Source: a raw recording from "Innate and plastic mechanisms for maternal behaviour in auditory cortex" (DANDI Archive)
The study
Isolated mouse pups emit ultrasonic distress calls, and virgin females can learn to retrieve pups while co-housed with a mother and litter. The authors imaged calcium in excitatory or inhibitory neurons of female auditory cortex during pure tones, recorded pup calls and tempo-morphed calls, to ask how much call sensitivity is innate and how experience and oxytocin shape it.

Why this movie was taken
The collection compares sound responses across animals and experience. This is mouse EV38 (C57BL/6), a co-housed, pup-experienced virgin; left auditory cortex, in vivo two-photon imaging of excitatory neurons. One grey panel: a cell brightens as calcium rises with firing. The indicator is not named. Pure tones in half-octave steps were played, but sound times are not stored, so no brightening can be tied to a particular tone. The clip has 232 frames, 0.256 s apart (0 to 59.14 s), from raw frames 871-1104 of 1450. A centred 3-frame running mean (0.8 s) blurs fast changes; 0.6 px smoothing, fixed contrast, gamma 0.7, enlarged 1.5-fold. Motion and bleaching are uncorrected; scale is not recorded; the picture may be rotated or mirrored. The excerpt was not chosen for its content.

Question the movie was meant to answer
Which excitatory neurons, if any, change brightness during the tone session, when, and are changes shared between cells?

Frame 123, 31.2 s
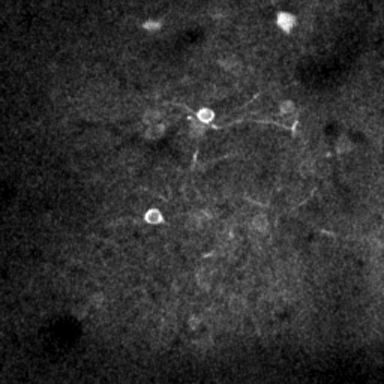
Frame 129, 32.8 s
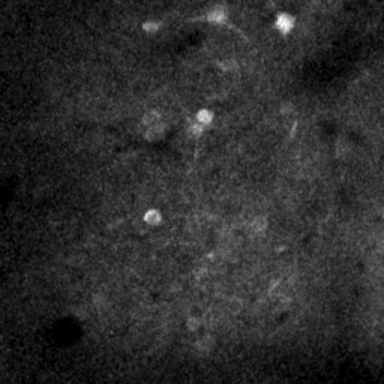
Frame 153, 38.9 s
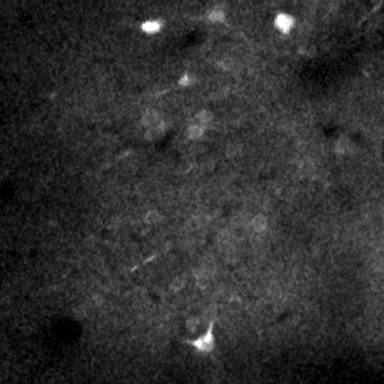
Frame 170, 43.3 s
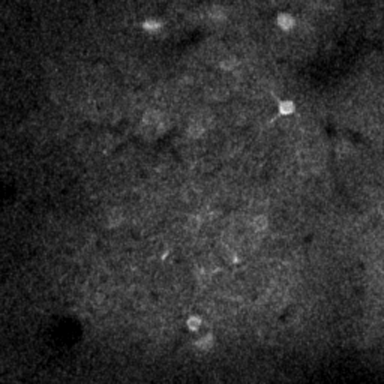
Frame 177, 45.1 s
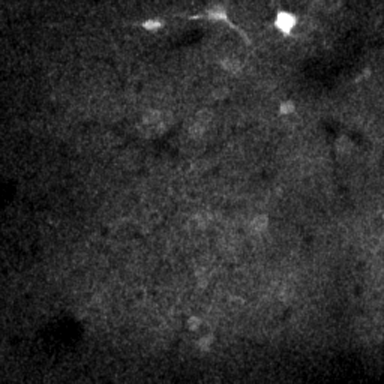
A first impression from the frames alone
Much of the broad dendritic event near 55.8 s repeats a constellation already lit at 26.9 s. Seen: at 26.9 s at least five pieces are lit: wedge, branched structure, oblique fragment, diagonal streak and left streak. All appear at matching places at 55.8 s. At 30.2 s the wedge, branched structure and oblique fragment return, but the two streaks are not evident. The notes link only the wedge and branched structure. Inference: the event may be largely one neuron's arbor cut repeatedly by the plane, with the soma elsewhere, so that 'broad recruitment' overcounts cells. The smaller 30.2 s event could be partial arbor activation or simply weaker. A repeating ensemble of several cells remains possible.

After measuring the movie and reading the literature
Scattered flashes recur together, possibly one neuron's dendrites
Five separate bright fragments in the auditory cortex lit up together in two of four events in one minute, with four or five of them clear in all four, so they may be slices through one neuron, but its cell body was not seen and they make up only about a quarter of the larger final event.

The decisive test could not be run: there is no z-stack, so whether the five fragments share a parent neuron is untested, and no cell body was identified.

What is seen is recurrence. Masks drawn at 26.9 s were compared with shifted copies at later events. All 5 of 5 pieces return at 30.2 s and at 55.8 s; 4 of 5 return at 54.5 s, an event the first reader missed. The 30.2 s event was thought to lack both streaks, but the diagonal streak returns at 0.60 of its earlier height, like branch, wedge and oblique (0.57-0.67); the left streak is weak. One scale factor per event fits all five pieces within noise in 4 of 4 events.

One neuron cut several times by the plane is the best reading, at about 70%. The bright pieces correlate at .90-.91 with the wedge, the streaks at .68-.71; sibling branches of identified neurons reach .92 (PMC6974354).

Several measurements go the other way. Two plainly separate somata correlate .89 and part clearly in only one of five events. The oblique piece rises with a different bright structure, without the wedge, in both movies, so its mask holds two sources. The branch twice rose without the wedge. Two other fragments matched the set exactly at 55.8 s but were silent at 26.9 and 30.2 s.

The only other movie of this field repeats the pattern partly: 3 of 5 pieces pass at frames 93-95, oblique is borderline and left fails. Two further movies show different fields.

'Much of' the 55.8 s event is true only near the centre: 50% of lit area in the central box, 26% over the wider field. Other parts precede it by about a second, follow by 0.4 s, or belong elsewhere. Counting fragments probably overcounts cells, but the event still has several sources.

The 0.8 s averaging could hide onset differences and makes lags under one frame uninformative; smoothing could blend neighbours, as with the oblique piece. Neither would make separate sites recur. The excerpt holds few events, and motion of up to 1.5 px accompanies two of them, though not the last two.

Global dendritic events and the overcounting problem are known. The source paper could not be opened. What is new is only this instance. A z-stack and factorisation of the full recordings would settle it.

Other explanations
1. Several neurons: a tightly coupled ensemble, or a core cell (branch, wedge) with one or more streaks from others. About 25%. For: the two-soma control; streaks correlate less (.68, .71); oblique has events shared with LR; left is absent in rec_15980570. Against: one scale fits all pieces in 4 of 4 events. The two-soma ratio range would be detectable for branch and wedge (error 5-6%), not for left.

2. Motion bringing an arbor into plane. About 4%. For: shifts up to 1.5 px around 26.9 and 30.2 s. Against: none at 54.5 or 55.8 s; static-pixel quality does not track wedge (r -.05); decay over about 1-1.5 s. Axial motion was not measured directly.

3. Processing artefact (averaging, display, splice). Under 1%: it could not place signal at the same five sites.

4. Parent is soma (340,145). Under 3%: lit at 55.8 s and at 23.8 s in rec_15980570, but not at 26.9, 30.2 or 54.5 s, and very bright alone near frame 68 of rec_15980570.

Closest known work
Nearest: PMC6974354 (passages opened). Branches of one identified V1 layer 5 neuron in a plane correlate .92; under 3% branch-specific events. Same: several pieces in one plane rising together. Differs: sparse labelling, z-stack, 120 Hz, visual cortex.

PMC6821494 (passages opened): most dendritic transients in motor cortex coincide with global events; somata imaged.

PMC12121936 (passages opened): groups regions of one cell by correlation and warns that ungrouped regions over-represent it; tested on CA1 axons. This already states the overcounting point.

PMC5871355 and PMC8376248 (abstracts only): factorisation; multi-neuron ensembles.

Left as new: only this instance, in this field of auditory cortex.

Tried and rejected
Whole-region correlation: 26.9 vs 55.8 s .49, vs 30.2 s .48, but also .32 vs 24.8 s, so not specific. First left mask empty, script failed; its threshold was then lowered, which favours finding it. Automated left peak at 30.2 s landed on the 31.2 s event. Soma/dendrite control .08, then .56, both contaminated. Twenty-component factorisation split the set in time. Convergence test post hoc. Uniform 0.42-0.44 scale in rec_15980570, used in my first draft, is dropped as support: two pieces are at the noise edge and left was 0.24. Single-event timing rejected as evidence of a shared parent.

